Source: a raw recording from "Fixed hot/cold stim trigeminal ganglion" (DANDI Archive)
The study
Larval zebrafish are imaged while flowing water is warmed and cooled in a fixed sequence, to ask how neurons of the trigeminal ganglion, which holds the head's somatosensory neurons, respond to hot and cold. The archive also names the lateral hypothalamus as a target.

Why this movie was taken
It is one of several planes (index 4) from fish 45, 6 days post fertilisation, nac -/-; Elavl3-H2B:GCaMP6s, each plane with its own run. It was not chosen for its content and may be uneventful. Grey shows H2B:GCaMP6s in neuronal nuclei, brighter as calcium rises. The file name says 'vglut', possibly a second label. The plane is aimed at the trigeminal ganglion but may include neighbouring brain and ganglia; nothing is labelled. Single panel, 0-1073 s, 198 frames, each averaging 5.4 s, so brief events are blurred; 0.434 µm per pixel; fixed contrast. No motion or bleaching correction; sideways or depth shifts can mimic activity. Water temperature: 24.6 °C at 0 s, 18.7 at 79 s, 25.0 at 108 s, 24.0 at 137 s, 30.4 at 176 s, 28.7 at 196 s, 33.5 at 231 s, 31.7 at 319 s, 18.3 at 417 s, 17.9 at 499 s, 24.8 at 545 s, 25.4 at 628 s, 31.9 at 664-734 s, 25.2 at 813 s, 24.1 at 870 s, 18.3 at 924 s, 17.9 at 972 s, 28.6 at 1024 s, 25.4 at 1053 s, 30.7 at 1073 s.

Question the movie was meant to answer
Does nuclear fluorescence change with water temperature, and if so in which cells and when, as distinct from tissue movement?

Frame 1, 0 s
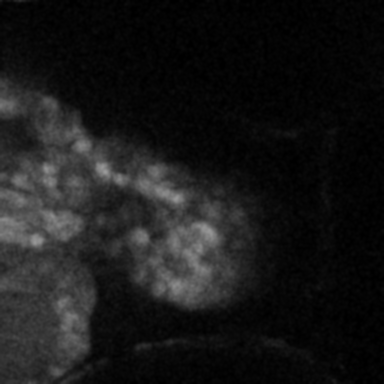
The trigeminal ganglion collects touch, pain and temperature signals from the skin of the head. Its neurons send one branch to the skin and another into the hindbrain. In other work, subsets of these neurons carry thermally gated channels such as TRPV1 and TRPA1, so warming or cooling should depolarise particular cells, let calcium enter and drive firing into the brain. H2B:GCaMP6s reports that calcium only after it reaches the nucleus, so its signals rise and fall slowly and outlast the spikes behind them.

Here a compact, rounded cluster of neuronal nuclei sits outside the brain, across a dark gap from it. It is probably the trigeminal ganglion, though a neighbouring cranial ganglion is possible. A chain of brighter nuclei runs obliquely from the brain's edge toward it, perhaps another ganglion or a strip of neurons along its margin. The brain contributes packed nuclei and a smoother, nucleus-poor area that is probably neuropil.

The water is at 24.6 °C, before the first cooling, so this is the reference state. Nuclei already differ in brightness, but a single frame cannot separate resting calcium from reporter expression or focal depth. The coming temperature steps will test whether individual nuclei change while their neighbours hold steady, which tissue movement would not readily produce.

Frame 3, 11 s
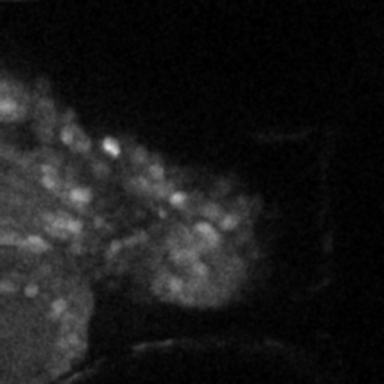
The head is shifting in depth relative to the focal plane, so different neurons are being sampled, and no thermal response can be read from this interval. Between 0 and 11 s the rounded ganglion loses nuclei from its brain-facing side while others appear along its outer edge, and in the brain some nuclei fade as new ones emerge. Gains and losses progressing together across separate tissues fit one-directional drift, probably the mounted fish or the focus settling, better than coordinated firing.

One nucleus at the brain-ganglion margin was not distinct at 0 s, appeared by 5 s and is now the brightest. Calcium could be rising in it, but simply coming into focus would look the same. The logged temperatures show no step yet, the next reading being 18.7 °C at 79 s.

The chain of nuclei noted at 0 s has broken into separate cells, so its continuity belonged to that depth. The 0 s frame is therefore a poor baseline for individual neurons.

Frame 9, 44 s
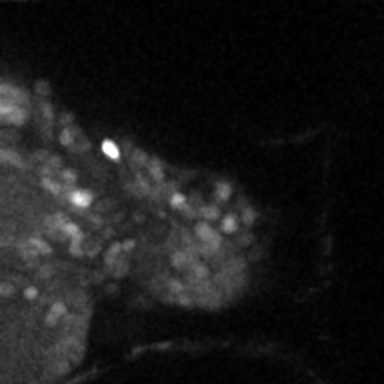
The tissue is still settling through the focal plane, more slowly than in the first 11 s, and this accounts for most of the change. Over 33 s, nuclei on the ganglion's outer, forward edge sharpen around a dark gap while several deeper in the cluster blur. Between ganglion and brain, a short streak resolves gradually into a small clump of nuclei. Such gradual replacement of cells fits a changing optical section better than firing.

Two nuclei stand out: the brightest one at the margin, and one inside the nearby brain edge. Both keep their place and brighten overall while several neighbours stay similar or dim. Calcium could be building in them, since the nuclear reporter rises slowly, but centring of strongly expressing nuclei in the plane would look the same. The marginal one now looks saturated, so further rises would be hidden.

The water has only begun to cool, from 23.7 °C at 32 s to about 22.4 °C now. The marginal nucleus was already near its ceiling by 16 s, when the water had hardly changed, so its first rise was not triggered by the main cooling ramp. Neither nucleus can yet be called cold-responsive.

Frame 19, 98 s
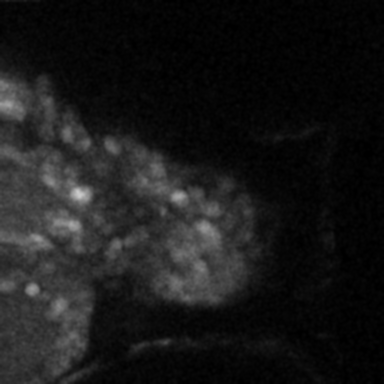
A small, scattered set of neurons probably responds to cooling. While neighbouring outlines barely move, one nucleus where the neuron strip meets the ganglion brightens by 71 s and further by 82 s, when an adjacent nucleus, one on the ganglion's outer edge and one at the chain's brain end are also bright. Water reaches its minimum, 18.7 °C, at 79 s, and most of the ganglion stays flat, so calcium entry into selected cells explains this better than drift. One cooling step cannot establish cold tuning, and handling or flow could also drive them.

A small round nucleus within the brain is bright at 49-60 s, dims by 71 s and is bright again at 82 s, suggesting activity not simply locked to cooling.

By 98 s these cells have dimmed. The long-saturated marginal nucleus holds to 87 s and falls to ordinary brightness by 98 s, as the water rewarms to about 23 °C, so it too may fire while the water is cool and stop as it warms. The plane has shifted as well: outer nuclei vanish and a brain streak emerges. Lost focus may therefore contribute to the timing of these losses.

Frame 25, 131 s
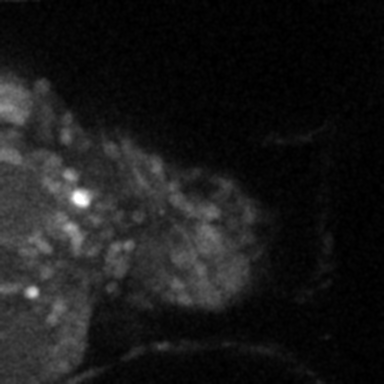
The neuron where the strip meets the ganglion is probably returning to rest as the cold ends. Its nucleus, already fading between 87 and 98 s as the water left its minimum, keeps dimming to 109 s, as the water reaches 25.0 °C at 108 s, while most nearby outlines change little. Most of that loss precedes the larger focal shift and modestly strengthens the cold-response reading, although some defocus may contribute.

From about 114 s the section drifts, apparently back toward the depth seen at 44 s: the dark gap in the ganglion's outer, forward part reopens and the clump between ganglion and brain resolves. Over the same period a nucleus at the brain edge brightens to apparent saturation by 131 s as a neighbour sharpens into view, so refocusing could explain it as well as calcium.

The small round brain nucleus dims by 109 s, rises at 114 s, dips at 120 s and is bright again at 131 s. Such repeated swings suggest intermittent firing not locked to temperature, though small depth jitter remains possible. Most ganglion neurons show no clear response to rewarming.

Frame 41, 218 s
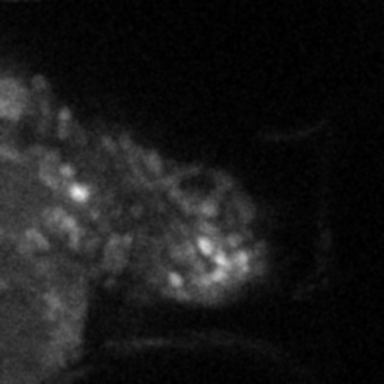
A cluster of ganglion neurons has probably fired together as heat builds. Five or more nuclei in the half of the ganglion away from its dark gap are near rest at 212 s and more than double in brightness at 218 s, as the water passes about 32.7 °C. So synchronous an onset, within one 5.4 s frame, could come from heat-gated channels, perhaps TRPV1, reaching threshold together. It could equally come from touch or flow-sensing neurons driven by a movement of the fish.

The milder warming, to 30.4 °C at 176 s, recruited little: one outer-edge nucleus flickers at 169 s and an outer-edge patch rises modestly by 191 s and falls by 202 s. Stronger heat may thus be needed for most of these cells, though one ramp cannot set a threshold.

The section also shifts slightly by 218 s, blurring the brain and dimming its saturated edge nucleus, so that loss is not evidence of inhibition. Refocusing cannot easily explain the bright ganglion nuclei, because the gap, its bordering cells and the surrounding anatomy still match the previous frame.

The intermittent brain nucleus fades by 147 s, before the warming, and stays dim through it.

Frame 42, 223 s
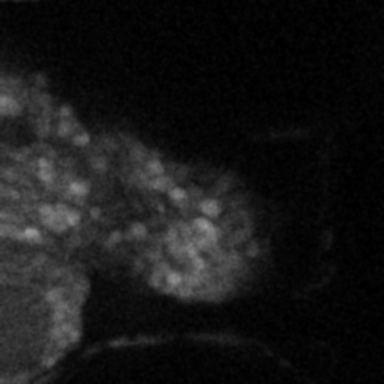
The head has probably jerked or shifted abruptly in depth as the water approaches 33.5 °C (logged at 231 s), so a different layer of neurons is now in view. Within about 5 s, the ganglion's dark gap closes over, its outer edge fades, separate nuclei emerge along the strip and between ganglion and brain, and the brain's saturated edge nucleus gives way to ordinary-looking cells and streaks. Calcium changes cannot reorganise the anatomy like this. A struggle against the heat is one possible cause, but thermal expansion or flow could also move the fish.

The loss of the bright ganglion nuclei is therefore not by itself evidence that their firing stopped. One bright nucleus near the ganglion's rear, brain-facing edge has a dimmer counterpart in nearly the same place, perhaps the same cell cut off-centre.

The order of events matters: the ganglion burst at 218 s came while the section still largely matched the frame before it, and the jump followed. The burst is therefore hard to explain as nuclei revealed by this shift. It might have been heat-evoked firing that led to a struggle, or mechanosensory firing at the start of one. The newly exposed layer shows moderate, fairly even brightness, but without a matched baseline its heat response is unknown.

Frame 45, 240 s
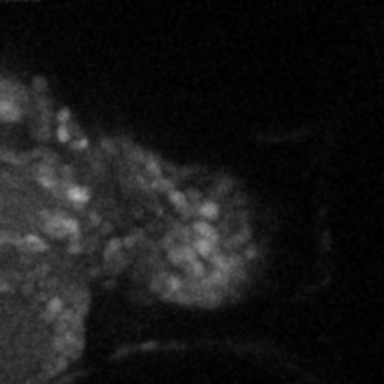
The ganglion's outer, rear neurons fire weakly together again with the water near its hottest. In the new layer they are flat at 229 s, but at 240 s, at about 33 °C, several nuclei in the same part of the ganglion as the 218 s burst brighten at once. Tissue around the ganglion matches the previous frame closely, so calcium explains this better than refocusing. Heat could drive the burst directly, or a struggle could excite touch or flow-sensing cells.

The head is also creeping after its abrupt shift. From 223 to 240 s the ganglion and brain slide rearward together by less than a nucleus's width. The brain's streaks give way to smoother, probable neuropil, and the round nucleus between brain and ganglion fades as an elongated clump resolves beside it.

A nucleus at the brain edge facing the ganglion brightens progressively, mostly between 234 and 240 s, while keeping its place among neighbours that change less. Heat-driven input or slow nuclear calcium could explain this, but so could centring in the plane. A ganglion nucleus beside the bright forward one also becomes distinct, with the same ambiguity.

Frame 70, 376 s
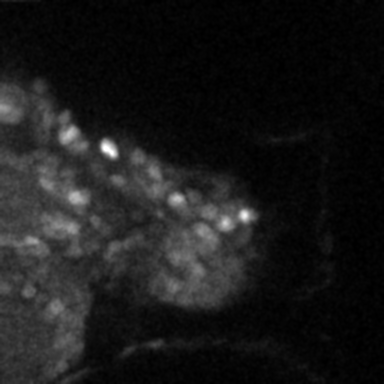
The ganglion switches from brief heat bursts to scattered firing as the water cools. The weak 240 s burst is over by 245 s. At 272 s, with the water steady near 32 °C, the outer, rear neurons light up together and strongly, and by 278 s they are almost back to rest, while tissue around the ganglion does not change. These neurons therefore fire in short volleys within sustained heat, not at a maintained level that slowly adapts. Heat-gated excitation, or mechanosensory firing during struggles, could produce such volleys.

A different pattern appears as water falls from 31.7 °C at 319 s. A nucleus at the chain's brain end flashes at 359 s, and by 376 s, at about 24 °C, nuclei brighten sharply at the ganglion's outer edge, where the strip meets it and along the chain, one to saturation. Most neighbours hold place and brightness, so calcium entry explains this better than movement. The arrangement resembles the first cooling, strengthening the cold-response reading. Cold-sensitive channels could drive it, or the change in temperature itself. A small round brain nucleus also appears, perhaps the intermittent one.

One of these ganglion nuclei had already been bright from about 267 to 294 s, while the water was warm, so it is not purely cold-tuned.

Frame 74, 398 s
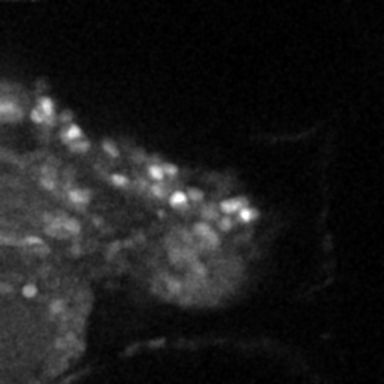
Different neurons are being recruited in turn as the water cools from 31.7 °C at 319 s toward 18.3 °C at 417 s. The chain nucleus that saturated at 376 s stays saturated at 381 s, then fades through 398 s. Its neighbour flashes at 381 s and fades by 392 s, while cells nearer the ganglion, where the strip meets it, and at the chain's brain end keep brightening to 398 s. On the ganglion's outer edge, one nucleus dims as an adjacent one rises and a third stays bright.

Outlines hardly move and rises sit beside falls, so calcium explains this better than a depth shift, although some newly distinct nuclei could be refocusing. Some cells probably signal the temperature change briefly and adapt, while others have lower cold thresholds or fire persistently.

The rounded ganglion body stays nearly flat, so cold responses concentrate in the strip and along the ganglion's outer, forward edge. The small round brain nucleus dips at 387 s and is bright again by 398 s, fitting intermittent activity.

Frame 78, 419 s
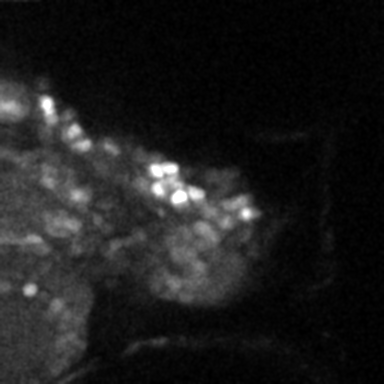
The water nears its coldest (18.3 °C at 417 s), and cold recruitment is now concentrating in a tight group of neurons where the strip meets the ganglion. One nucleus there brightens sharply between 398 and 403 s and saturates by 409 s. Its neighbours climb more gradually to 414 s, beside one already saturated, and most hold that level at 419 s. Such staggered onsets suggest that these cells have different cold thresholds, though ceiling brightness hides further rises and slow nuclear calcium could prolong the signal.

Other neurons are switching off. An isolated nucleus on the brain side of the group fades between 403 and 414 s, and one on the ganglion's outer edge dims. In the chain, one nucleus falls as its partner rises. Outlines stay nearly fixed, so movement explains little of this. Cells that fade during cooling probably adapt, while those still bright may encode cold itself; the coming cold plateau should separate the two.

The ganglion's rounded body remains flat, and the small round brain nucleus dips from 403 s and recovers by 419 s, again intermittent.

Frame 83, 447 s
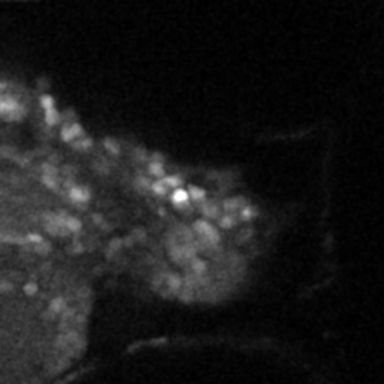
Most of the cold-recruited neurons are now adapting although the water is probably still cold (18.3 °C at 417 s, 17.9 °C at 499 s). In the group where the strip meets the ganglion, one nucleus drops sharply between 419 and 425 s and is lost among its neighbours by 430 s. Its partner and several others fade gradually to 447 s, as do the brain-end chain cells and the bright outer-edge nucleus. The likely cause is declining firing, through channel inactivation or falling excitability, while calcium is cleared from the nuclei.

One neuron stays saturated, making it the best candidate for signalling sustained cold, though its saturated area shrinks and clipping could hide a decline. A cell in the middle of the group becomes more distinct at 430 s, then softens, possibly a late response.

Outlines hold and the rounded ganglion body stays flat, so movement explains little, though slight defocus may have sharpened the abrupt loss. Many cells still bright at 419 s were therefore slow adapters rather than steady cold sensors. The intermittent brain nucleus dims by 425 s and stays low.

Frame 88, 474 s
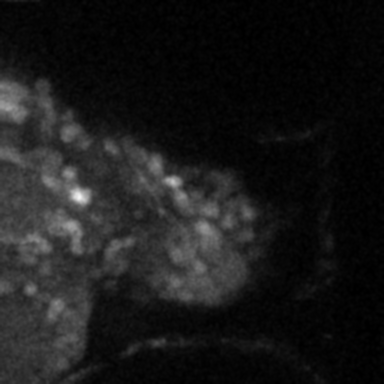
The activity baton passes between two adjoining neurons where the strip meets the ganglion, with the water probably still near its coldest (17.9 °C at 499 s). The saturated nucleus fades from 452 s and is ordinary by 468 s. Its forward neighbour brightens at 452 s, stays saturated from 458 to 468 s, then drops sharply by 474 s, when nearby outlines barely change. That late burst under steady cold suggests delayed or intermittent firing rather than a simple response to cooling.

A slow depth shift weakens this reading: from about 458 s the forward chain blurs, faint streaks emerge along the strip, possibly nerve fibres, and cells sharpen between brain and ganglion. It could contribute to the first cell's loss, and to the brightening of the brain-edge nucleus, beside which a small neighbour also appears.

The first cell can therefore no longer be called a sustained cold sensor, as suggested at 447 s: it either adapted or left the plane. The rounded ganglion body still shows no coordinated cold response.

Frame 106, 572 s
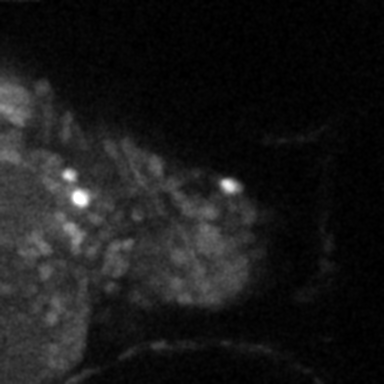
Two neurons fire briefly as the water rewarms, and both lie where cells also lit up during cooling. After a quiet end to the cold, with the late-firing cell where the strip meets the ganglion fading further by 490-507 s, a nucleus in the chain saturates at 523-528 s and one in the ganglion's outer, forward part brightens strongly. Both were dim at 507 s and are mostly back down by 539 s, while neighbours hold place and brightness, so calcium explains this better than movement. Water rises from 17.9 °C at 499 s to 24.8 °C at 545 s, passing about 21 °C at 523 s. Nuclei at these same two positions were bright at 381 s, as the water cooled through about 23 °C. If they are the same cells, they may signal temperature change in either direction, or fire over a middle range of cool temperatures; touch, flow or spontaneous firing could also drive them. The ganglion's rounded body stays flat.

Between 556 and 572 s the section shifts: the dark gap reopens and the chain fades. The brain-edge pair now looks much as it did at 131 s, when the gap was also open, so refocusing probably explains much of its brightness. An outer-edge nucleus beside the gap is faintly up by 556 s and saturates by 572 s; it may be active near 25 °C, but the shift contributes.

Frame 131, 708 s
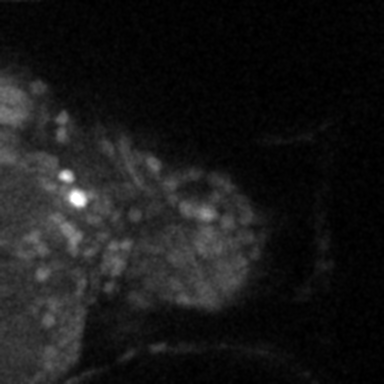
A group of ganglion neurons fires two brief volleys in the heat. The rounded body is flat when the water first reads 31.9 °C at 664 s. At 686 s a crescent of nuclei along its outer and rear half brightens, is back to rest by 692 s, brightens more strongly at 703 s, and is again at rest by 708 s. The water holds at 31.9 °C and the surrounding anatomy barely changes. The crescent resembles the bursts at 218 and 272 s, so calcium is the better explanation. Its return to rest within one frame shows short synchronous discharges, not a sustained heat response that adapts. Heat may trigger them directly, or through struggles that excite mechanosensory neurons.

A neuron on the gap's inner border behaves differently: it brightens gradually from about 670 s and is still rising at 708 s, making it a candidate for sustained warmth signalling.

The saturated outer-edge neuron is dim at 594 s, rises at 615 s, is almost fully bright again at 621 s and is dim by 632 s. With the section fairly stable and the water near 25 °C, this suggests intermittent firing rather than a steady signal of that temperature. The brain-edge pair stays bright throughout, so it does not track this warming.

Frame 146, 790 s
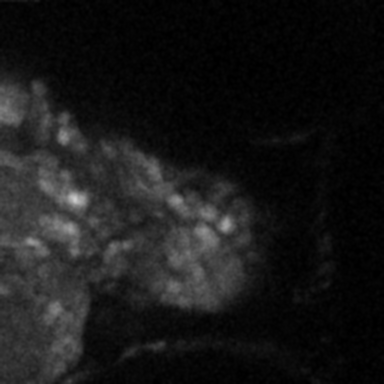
A ganglion neuron brightens late in the heat and stays bright, but it is probably not a dedicated heat cell. Its nucleus, just outside the gap's inner-border cell, is dim at 703 s but bright by 719 s, when the surrounding anatomy barely moves and the water is still at 31.9 °C. A nucleus at this position was also bright in the warm water around 272-289 s, during cooling at 381 s and during rewarming at 523 s, so it may respond to several conditions or fire spontaneously. It stays bright through 773 s, past the end of the 31.9 °C plateau at 734 s; slow nuclear calcium or continued firing could sustain it. A neighbour nearer the outer edge brightens only at 724-730 s. The inner-border neuron holds to about 752 s, then softens as the water cools, weakly supporting sustained warmth signalling. The rest of the rounded body stays near rest apart from a faint rise at 719 s.

Between 773 and 790 s the section shifts: the gap narrows, the strip fills in and the clump between ganglion and brain thins. Sharper ganglion nuclei and a brighter cell where the strip meets the ganglion may simply be refocused, so cooling toward 25.2 °C at 813 s cannot be credited. The brain-edge pair falls together with this shift, supporting a depth-dependent contribution to its earlier brightness.

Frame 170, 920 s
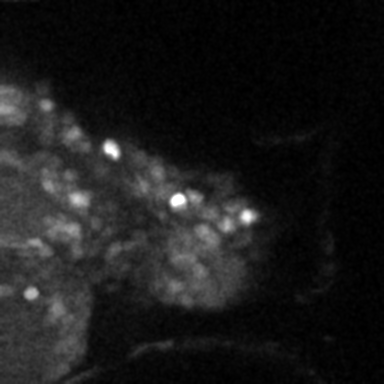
Cold-responsive neurons are probably being recruited for a third time. Between 899 and 920 s, as the water falls from 24.1 °C at 870 s toward 18.3 °C at 924 s, one nucleus in the chain and another where the strip meets the ganglion saturate, and one on the outer edge brightens sharply. The surrounding anatomy barely shifts and the rounded body stays flat over these seconds, so calcium entry explains this better than refocusing. The repeated arrangement strengthens the cold reading, though cell identities remain uncertain.

Just before, at 893 s and about 21.6 °C, the rounded body's outer, rear neurons fire one brief volley that is over by 899 s, with no change in the tissue around them. Heat is therefore not required for these volleys. A struggle or other mechanical trigger becomes more likely, with heat perhaps only making it more frequent.

The junction neuron also brightens after 790 s, peaks near 828 s and fades by 877 s. This makes an active response to the earlier fall from 31.9 to about 25 °C more plausible than the 790 s note allowed, so it may sense cooling itself as well as absolute cold.

The neuron that brightened late in the heat fades by 833 s but is as bright again at 920 s, so it is not purely heat-tuned.

The small round brain nucleus lights up by 877 s, before the ganglion's surge. It has now been active around all three coolings, but its activity near 24 °C at 131 s argues against simple cold tuning.

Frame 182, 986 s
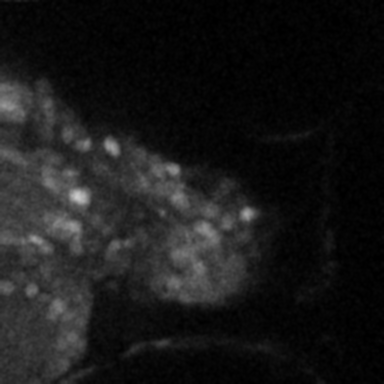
Cold-responsive neurons are recruited in sequence and then mostly adapt, although the water stays near its coldest (18.3 °C at 924 s, 17.9 °C at 972 s). As the junction neuron begins fading, a forward strip cell and an outer-edge neighbour brighten by 931 s. Two more cells along the outer, forward edge follow by 942 s and are dim again by 964-975 s. The chain neuron lasts longest, saturated to about 953 s and much dimmer by 986 s. Falls before rewarming repeat the second cooling, so most of these cells probably report the onset of cold more strongly than its persistence, perhaps with different thresholds.

The original outer-edge neuron dims by 964 s and rebrightens at 975-986 s while nearby outlines hold, suggesting a second burst under steady cold. The rounded body remains nearly flat.

The small round brain nucleus fades by 942 s, while the brain-edge nucleus brightens from about 964 s, as in the previous late cold. A slight shift, which alters the chain's brain end by 986 s, may contribute.

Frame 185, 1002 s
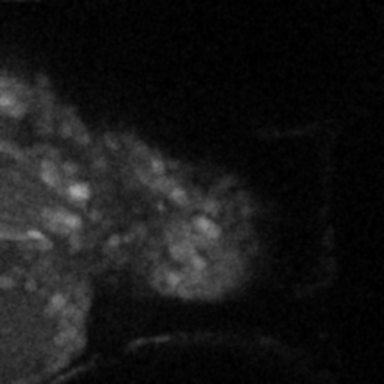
The head is shifting through the focal plane as the water rewarms quickly (17.9 °C at 972 s, about 23 °C at 991 s, 26.7 °C at 1002 s), so the sudden loss of bright neurons cannot be read simply as the end of cold firing. From 986 to 991 s the outer-edge, chain and junction nuclei dim together, and by 997 s the first two have almost vanished. Brain and ganglion also slide together by less than a nucleus's width, a streak in the brain lengthens and small round brain nuclei fade, all favouring a change of depth. Falling activity may well contribute: the chain nucleus had been fading since 964 s, and at the first rewarming it lost its signal just as fast, between 87 and 98 s. The duration of the outer-edge cell's second burst is now unknown.

A few nuclei in the rounded ganglion body become more distinct, probably by refocusing, with no coordinated rise, so none of its brief volleys accompanies this warming. The brain-edge nucleus softens slightly but stays bright, so its rise late in the cold does not reverse promptly.

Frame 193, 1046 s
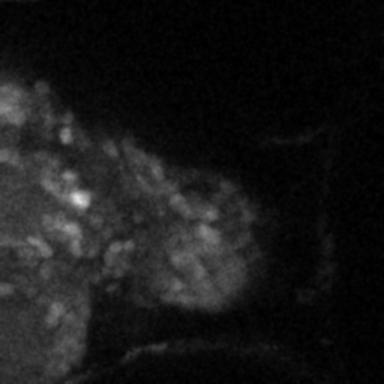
The head is drifting through the focal plane again, and no clear heat response emerges. Between 1002 and 1046 s the dark gap in the ganglion's outer, forward part gradually reopens, the clump between ganglion and brain resolves, the brain's streak shortens, and all tissues slide slightly rearward together. This resembles the section seen around 131 and 572 s.

The rounded ganglion body softens without a coordinated rise or a brief volley. Water peaks at 28.6 °C at 1024 s and falls to 25.4 °C at 1053 s. This agrees with the volleys being commonest above about 30 °C, although defocus could hide weak ones.

A small nucleus at the forward brain edge, faint at 1002 s, brightens from 1019 s to about 1040 s. It may respond to warming, but nearby nuclei sharpen too, so refocusing is equally plausible.

The brain-edge nucleus brightens again by 1046 s, once more as the gap opens. This strengthens its dependence on depth and weakens the suggestion at 1002 s that its late-cold rise was a neural response.

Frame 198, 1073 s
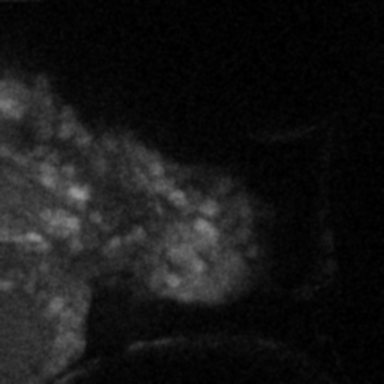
The outer, rear ganglion neurons probably fire one more brief volley, just before the head shifts. The rounded body is flat through 1057 s. At 1062 s one round nucleus within it and several along its outer, rear half brighten, together with a nucleus where the strip meets the ganglion, while the brain-edge pair and most of the clump between brain and ganglion hold. The location resembles the earlier volleys, and tissue around the ganglion still matches the previous frame, favouring calcium over focus. However, this volley is weak and its pattern matches the others less closely. The water has only reached about 27 °C, so strong heat cannot be the sole trigger.

By 1068 s the gap narrows, the clump becomes a thin chain and the brain's streak lengthens, as in earlier shifts. As at 218-223 s, a volley is followed at once by a depth shift. A struggle could account for both, either exciting mechanosensory neurons or being driven by their firing. Water reaches 30.7 °C by 1073 s without a further rise, although the change of section could hide one.

The brain-edge nucleus dims with this shift, again showing depth dependence. The small forward brain-edge nucleus weakens from 1057 s, before the main shift, so a brief calcium signal remains possible.

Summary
Thermally sensitive somatosensory neurons turn skin temperature into firing and calcium entry, which H2B:GCaMP6s reports from the nucleus. In this fish, sparse neurons along the strip, its junction with the probable trigeminal ganglion, and the ganglion's outer, forward edge brightened during three coolings (71-82, 354-419 and 899-942 s). In the second, cells rose in turn, with a tight junction group bright at 419 s. Most faded while the water stayed cold, so they probably report cooling more strongly than sustained cold. At least two of these positions also lit up on rewarming (523 s), and one of them in warm water too, so not all are cold-specific.

The rounded ganglion body did something different. Its outer, rear nuclei lit up together in brief volleys, each lasting about one 5.4 s frame, at 218, 240, 272, 686 and 703 s in water near 32-33 °C. Similar volleys also came at 893 s (about 21.6 °C) and, weakly, at 1062 s (27 °C). The body stayed flat between them, so this is not a sustained heat response that adapts.

The head repeatedly changed depth, abruptly at 218-223 s and again around 556-572, 773-790, 986-1002 and 1062-1073 s, so few cells can be followed throughout.

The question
Partly. Nuclear fluorescence probably changes with temperature in selected neurons. Cooling is the stronger case: at 376-419 and 899-920 s, strip, junction and outer-edge nuclei brighten while outlines hold and the ganglion body stays flat, which movement of the plane would not readily produce. In heat, the volleys of the outer, rear nuclei are real calcium signals rather than refocusing, since the surrounding anatomy is unchanged at 272, 686 and 703 s. In recordings of two neighbouring planes of this fish the same region also fired brief volleys, at other moments but in water above 30 °C. Heat thus makes them more likely, but their irregular timing, the volley at 893 s and the depth shifts straight after 218 and 1062 s leave open that struggling, not temperature itself, drives them. A neuron on the dark gap's inner border, bright from about 670 to 752 s, is a weak candidate for sustained warmth. Depth shifts better explain the reorganisation at 223 s, much of the sudden loss at 991-997 s and much of the brain-edge nucleus's brightness, which rises as the ganglion's dark gap opens. Thresholds and cell identities remain unresolved, because depth drifts and bright cells saturate.

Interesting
1. Cooling responses and brief volleys occupy different places: strip and forward edge versus outer, rear body. The trigeminal ganglion lies close to the anterior lateral line ganglion, between eye and ear, and in one study water jets drove some lateral line neurons but no trigeminal ones (PMC10423815). The rounded body could therefore be a mechanosensory ganglion firing during heat-provoked struggles, or a heat-sensitive part of the trigeminal ganglion. Confident of the separation and of the volleys' brevity, unsure of the cause. Faster imaging with tail tracking, paralysis, and lateral line and TRPV1 labels would test it.

2. Some neurons fire late in steady cold. A junction cell saturates at 458-468 s as its neighbour fades, and the outer-edge position rebrightens in both cold periods, at 463-468 and 975-986 s. Delayed recruitment, intermittent firing or a behavioural trigger could explain this. Low to moderate confidence, since the plane was shifting during the first. Repeated long cold steps with a cytosolic indicator and tail tracking would show whether the bursts recur.

3. A small round brain nucleus is intermittently active around all three coolings, but also near 24 °C at 131 s. It might receive thermal input or follow arousal. Low confidence. Randomised temperature steps, constant-temperature controls and trigeminal ablation would distinguish these.

